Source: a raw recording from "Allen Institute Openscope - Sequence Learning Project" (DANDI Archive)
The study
Head-fixed mice on a running wheel passively watched three 2 s greyscale natural movie clips (A, B, C) while two-photon calcium imaging covered four visual cortical areas at two depths each. Random-order sessions came before and after training sessions, in which A-B-C was repeated for 50 min, then 20 min of random order. The study asks whether cortical neurons come to predict a learned sequence, and whether this is common to several areas.

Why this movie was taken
It is one of many recordings, an excerpt not chosen for its content, from a training session (repeats 263-273 of 500, 26 min in; one earlier training session on record). Awake male mouse 683238, 101 days old, Cux2-CreERT2;Camk2a-tTA;Ai93: GCaMP6f in upper-layer excitatory neurons brightens when a cell fires. Anteromedial visual cortex (AM), one plane, 163 µm deep. Left: fluorescence. Right: dF/F over each pixel's median in this clip, 0% black to +79% white, so steady brightness is removed. Flickering speckle is noise. 142 frames, about 0.42 s apart (4 raw frames averaged), 0-59.32 s; 1.21 µm pixels, smoothed, motion-corrected. Clips run back to back: A from -1.2 s, B 0.8, C 2.8, then A again at 4.8 and about every 6 s (last A 58.9). Running speed 0 throughout.

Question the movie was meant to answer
Which cells, if any, change in brightness, when, and is the timing related to particular clips or their order?

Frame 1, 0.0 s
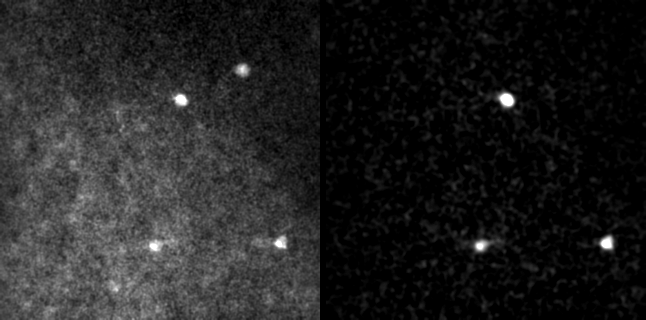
These are upper-layer excitatory neurons in the anteromedial visual area, 163 µm deep in a mouse sitting still. When one spikes, calcium enters through voltage-gated channels and binds GCaMP6f, which brightens within a fraction of a second and fades over the next several hundred milliseconds, so brightness is a blurred record of recent firing. Around the cell bodies, the diffuse haze is neuropil, the mingled dendrites and axons of labelled cells. Higher visual neurons receive feedforward input from primary visual cortex and feedback from other areas, so a cell could follow a clip's content, its place in the learned order, or internal state. The repeating A-B-C gives about ten cycles in which to look for firing locked to one phase.

Now, 1.2 s into clip A, activity is sparse. Three well-separated somata stand above their own medians, the strongest in the half of the field that also holds a steadily bright cell, the other two far across the neuropil. These three have probably fired within the last second or so. The steadily bright neighbour shows no dF/F rise, so it is either at its usual activity level or simply rich in indicator. One frame cannot tell whether clip A drove the firing; recurrence can.

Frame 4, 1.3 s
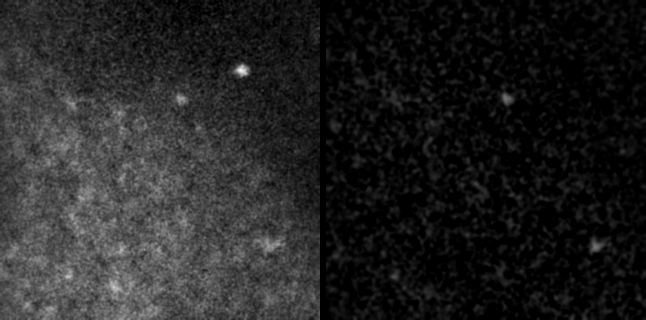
The three active neurons are falling silent and clearing their calcium, each at its own pace. The two far cells drop to faint remnants within 0.4 s and are lost in the noise by 0.8 s, which fits a few spikes just before the movie began, followed by pumps and exchangers removing calcium and GCaMP6f releasing it. The strongest cell still saturates the dF/F scale at 0.4 s, then dims through 0.8 s to a weak residue at 1.3 s. It probably fired a larger or longer burst during clip A, though clipping hides its true peak.

Clip B starts at 0.8 s, and half a second in, no soma has responded strongly. A weak patch does appear beside the far-edge cell, offset by roughly a soma's width, so it may be a neighbouring cell or process rather than that cell refiring. The steadily bright neuron still shows no dF/F rise. Whether these three prefer late A awaits the next presentation at 4.8 s.

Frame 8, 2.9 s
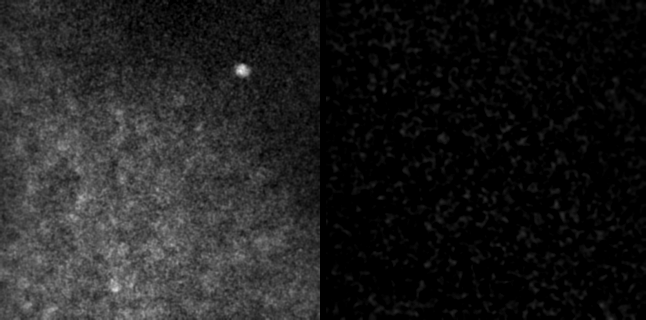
One neuron fires briefly in the middle of clip B, then this plane goes nearly silent. At 1.7 s, about 0.9 s into B, a soma on the side of the field away from the steadily bright cell rises above its median, after only a faint hint at 1.3 s. It is weaker by 2.1 s and lost in the noise by 2.5 s. Such a small, short transient probably reflects a few spikes, so calcium clears quickly. Its timing would suit a response to a particular moment in B, but spontaneous firing would look the same until B returns at 6.8 s.

The strongest early cell and the patch by the far edge have dropped out of dF/F by 1.7 s, so neither kept firing through B. The dF/F background also looks quieter at 2.5 and 2.9 s, but the dim part of the field with few labelled cells drops by a similar 2-3%, so this need not mean less neuropil activity. Clip C began only 0.1 s ago, too recently for GCaMP6f to report its effect.

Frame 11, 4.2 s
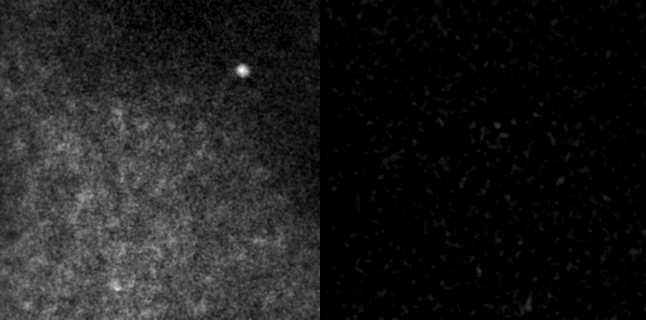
The neurons in this plane stay silent through the first 1.4 s of clip C. No soma rises clearly above its median between 2.9 and 4.2 s, and the four sites active earlier remain quiet. That is long enough for GCaMP6f to report a brisk burst, so on this pass early and middle C drove no strong firing in these cells. One or two spikes could still be hidden: in mice with GCaMP6 transgenes, this line included, population imaging usually misses such small events [PMC8060029]. The steadily bright neuron again shows no dF/F rise.

By 4.2 s the dF/F background is sparser than at 3.4 s, meaning fewer pixels exceed their medians. The neuropil has dipped by about 3%, but the dim, label-poor part of the field dips with it, so a field-wide change in light is at least part of the cause. A faint patch at the far edge from the bright neuron barely exceeds the speckle, so only persistence would make it a response. Silence in upper-layer excitatory cells is common in other cortical recordings, where inhibition keeps firing sparse.

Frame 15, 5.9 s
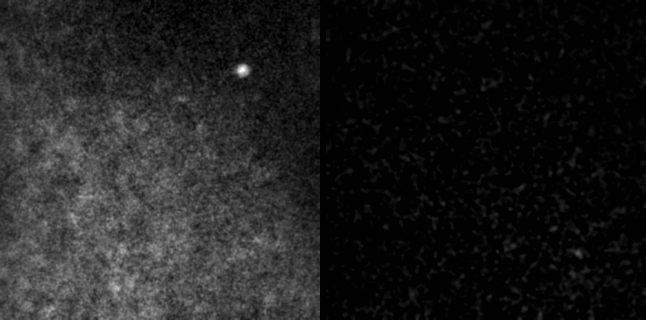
As clip A returns at 4.8 s, a few scattered neurons fire briefly and weakly, ending the silence of clip C. One soma, touching a persistently brighter neighbour, rises at 5.0 s, strengthens at 5.5 s and is nearly back to baseline by 5.9 s. Its bright rim and dark centre are typical of GCaMP6f, which is largely kept out of the nucleus. Rising within about 0.2 s of A's onset, it may be responding to the C-to-A transition, anticipating A, or firing spontaneously; one pass cannot separate these.

At 5.5 s three other separate sites brighten faintly, one near the edge in the bright cell's half, and all fade by 5.9 s. They were probably driven by a few spikes each, perhaps by shared input early in A, though single-frame signals are weak evidence.

At 5.9 s, close to the same point in A as the first frame, the strong opening response has not recurred, which weakens the idea of reliable late-A tuning.

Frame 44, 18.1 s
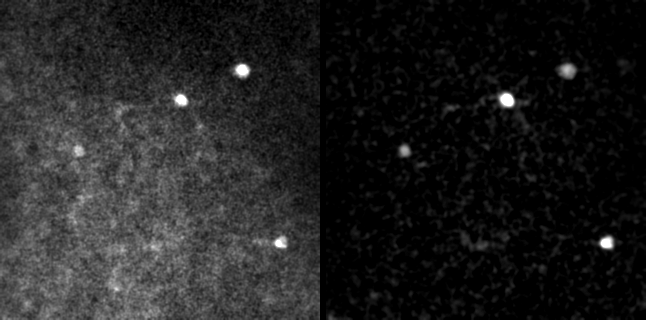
Two neurons now look tuned to late clip A: the one nearest the steadily bright cell and one by the far edge on that same side. Both skip the second A altogether, staying silent to its end at 6.7 s, but fire strongly about 1.4 s into A at 12.2 s, have cleared by 13.0 s, and are bright again 1.3 s into the next A at 18.1 s. These passes cannot tell whether the clip's content or its learned position drives them, and the skip shows that the drive can fail.

The soma that fired in the middle of the first B now looks locked to that moment. It rises again at 7.6 and 13.5 s, each time 0.7-0.8 s into B. A small cell adjoining the bright neuron rises near the B-to-C switch at 8.8 and 14.7 s. A small cluster and two separate somata fire late in the third B, and the cluster outlasts the switch to C; they did not do so in the earlier Bs.

The steadily bright neuron then bursts at 15.6 s, 0.7 s into C, and calcium also rises in its dendrites, probably through back-propagating spikes. The dendrites are back at baseline by 16.4 s, as thin processes clear calcium faster, while its soma is still dimming at 18.1 s. It was quiet in the two earlier C clips, so its burst is not reliably tied to the clip.

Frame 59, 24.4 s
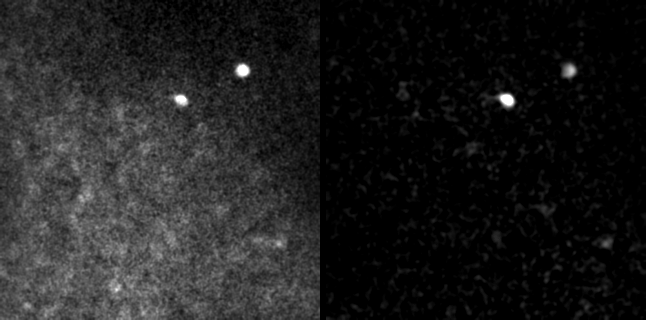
The neuron nearest the steadily bright cell fires in late clip A for a third consecutive A: it is near baseline by 19.4 s, stays quiet in B and C, is still silent 0.7 s into the new A, begins to rise at 24.0 s and is strong at 24.4 s, 1.6 s in. That supports phase-locked firing, though a fixed order cannot separate clip content from learned position. Its far-edge partner shows only a weak rise this time, strongest at 24.0 s, so it responds less reliably.

Other neurons mark other moments of the cycle. A soma cut by the field border fires 0.7 s into A at 23.6 s, as it did early in the two previous A clips. Another rises at 18.9 s, as A gives way to B. The mid-B neuron fires again at 19.8 s. The small cell adjoining the bright neuron lights up by 21.0 s, at the B-to-C switch for the third time running.

The steadily bright neuron bursts again by 20.2 s, 1.3 s into B, with calcium rising along several dendrites. Its previous burst came in C, so internal or recurrent drive seems likelier than either clip. The dendrites are nearly clear by 21.0 s while the soma fades through 24.4 s, probably because a large calcium load leaves the cell body slowly, perhaps with some continued firing.

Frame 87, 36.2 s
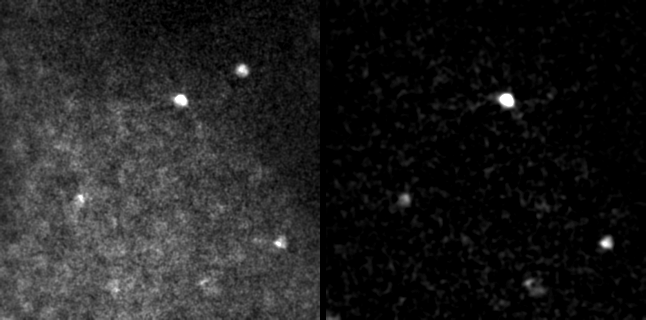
The neuron nearest the steadily bright cell has now fired in late clip A on five consecutive presentations, making it this plane's strongest phase-locked cell. It is saturated at 30.3 s, 1.4 s into A, decays to a residue 0.3 s into B, stays at baseline through the rest of B and C, shows at most a trace 0.5 s into the next A, and is saturated again at 36.2 s. Spontaneous firing would rarely repeat this way, so a visual feature late in A, or a learned position in the sequence, probably drives it.

Its far-edge partner is weak at 30.3 s but strong at 36.2 s, so it shares the phase with more variable gain. Three weaker neurons keep their own phases in turn: one at the A-to-B switch (24.8 and 30.7 s), the mid-B neuron (25.7 and 31.6 s), and the small cell adjoining the bright neuron at the B-to-C switch (26.9 s, faintly at 32.8 s). Together they tile the cycle, as expected if each is driven by a different moment of the clips. Others fire irregularly, among them two somata late in B and one 1.2 s into C, and two more sites accompany late A at 36.2 s. These need repeats before they count as tuning.

The steadily bright neuron does not burst again; its soma fades to near its median by about 28 s.

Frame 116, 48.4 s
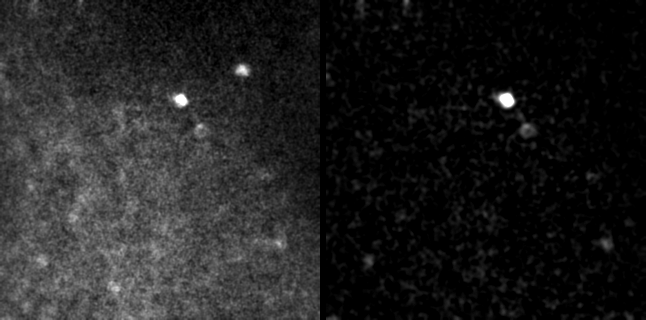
The neuron nearest the steadily bright cell keeps its late-A firing, now on seven consecutive presentations. It is saturated by 42.1 s, 1.2 s into A, falls to a trace 0.4 s into B, and stays quiet through the rest of B and C. It is still silent 0.6 s into the next A but strong by 48.0 s and saturated at 48.4 s. With no build-up through C or early A, a visual feature partway through A is probably the simplest trigger, though learned timing could also be this precise.

Its far-edge partner shows no clear rise in the A at 42.1 s but a moderate one at 48.0 s, already fading at 48.4 s, so its drive sometimes falls short. A soma that had lit up with them at 18.1 s fires strongly at 42.1 s, so it also belongs to clip A, but only on some passes. The two extra sites from 36.2 s do not recur in late A, weakening the case for their tuning.

The border neuron fires early in both A clips. The A-to-B neuron fires at 37.0 and 42.9 s and the B-to-C neuron at 38.7 and 45.0 s; the mid-B neuron fires at 37.9 s but skips the next B. A close neighbour of the phase-locked neuron fires weakly at 48.0-48.4 s, its ring shape marking a soma with an indicator-poor nucleus. The steadily bright neuron shows no burst.

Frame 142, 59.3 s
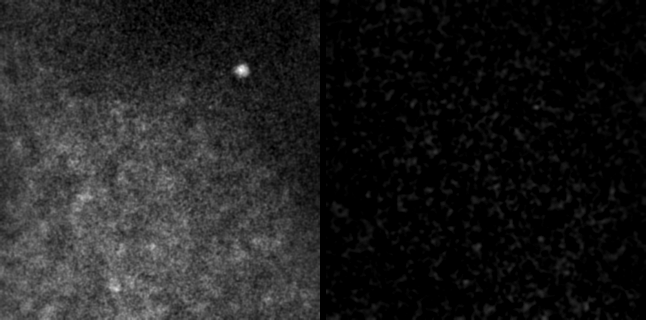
The phase-locked neuron near the steadily bright cell fires in late clip A for an eighth consecutive time: silent 0.5 s in, rising at 53.9 s, saturated at 54.3 s, 1.4 s in, dimmer by 54.7 s and at baseline 0.6 s into B. It stays quiet through C and, at 59.3 s, 0.4 s into the next A, so the movie ends before its window. Its far-edge partner joins with a moderate rise that peaks earlier, at 53.9 s, and is gone by 54.7 s, fitting fewer spikes and a slightly earlier trigger in A. The neighbour that fired at 48.4 s does not recur.

The weaker phase-locked neurons still follow the clips. One fires at both A-to-B switches, most strongly at 48.8 s. The mid-B neuron fires at 49.6 and 55.5 s. The small cell adjoining the bright neuron skips the C that starts at 50.9 s but rises at 56.8 s, just before the next C. Other firing is sparse, and the bright neuron shows no burst. Flashes at the field's corner come and go too abruptly to trust, possibly from motion at the border.

Clip A is thus marked by one very reliable cell, and several weaker cells mark other moments of the cycle. The fixed order here cannot separate content from prediction.

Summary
Upper-layer excitatory neurons in AM fire sparsely, and each burst lets in calcium that brightens GCaMP6f for about a second. Most cells stayed near their own medians, as at 2.9 and 59.3 s, and many active ones fired briefly and irregularly. One neuron fired strongly late in clip A in nine of ten passes, skipping only the second A. A partner by the far edge shared this phase in eight passes with variable strength. Weaker neurons marked other moments: a border soma early in A, one at the A-to-B switch, one in mid B and one at the B-to-C switch.

The steadily bright neuron behaved differently. It burst at 15.6 and 20.2 s, its dendrites lighting up with the soma, and then faded slowly until about 28 s. With no running, locomotion cannot explain these changes. Stimulus drive probably explains the phase-locked firing, and internal or recurrent input the large bursts.

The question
This movie answers which cells change, and when. The strongest cell is locked to late A, about 1.2-1.6 s in (0.0, 12.2, 18.1, 24.4, 30.3, 36.2, 42.1, 48.4 and 54.3 s). The mid-B cell fired 0.6-1.1 s into nine of ten B clips, the B-to-C cell around eight of ten switches, and the A-to-B cell at all seven switches from 18.9 s on. The bright neuron's bursts, 4.6 s apart, fall in C and then B, so they do not follow the 6 s cycle.

The fixed order cannot separate content from learned position. A random-order recording of the same field in this mouse a week later largely can. What look like the same cells kept their clip: the late-A cell responded clearly in nine of ten A clips, after grey, A, B or C, and in none of 20 other presentations; the A-to-B cell followed all ten A clips whatever came next; the mid-B and B-to-C cells fired in all three B clips, even when A followed. Content therefore suffices to drive them, although order could still change response size. Silence at the onset of A gives no sign of anticipation.

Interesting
First, the bright neuron's soma stayed raised for about 8 s after its second burst, while its dendrites cleared within about 1 s. The soma decayed with a time constant of 2-3 s, against roughly half a second in the late-A cell. A large calcium load, strong indicator buffering or continued firing could cause this; an unhealthy, overexpressing cell is also possible. It also burst in recordings a day earlier and a week later, in the later one over a grey screen, which favours a surviving cell with internal drive. Spike recording, and a check for indicator in its nucleus, would separate these.

Second, failures were partly shared. The late-A cell, its partner, the border soma and the A-to-B cell were all silent in the second A, yet the mid-B cell fired as usual just after it. A brief change in gaze or arousal could do this. The partner also failed alone near 42 s, so it has variability of its own. In V1, responses to a repeated movie are likewise fixed in time but variable in gain, there across weeks [PMC8397750]. Correlating these responses with pupil size and gaze over all 500 repeats would test this.

Third, late A had changing members. A soma lit at 18.1 s returned at 42.1 s and fired only in A, while two others at 36.2 s did not repeat there. A stable core with occasional members could reflect a probabilistic ensemble, or coincident spontaneous firing. Comparing co-activity with trial-shuffled data would decide.

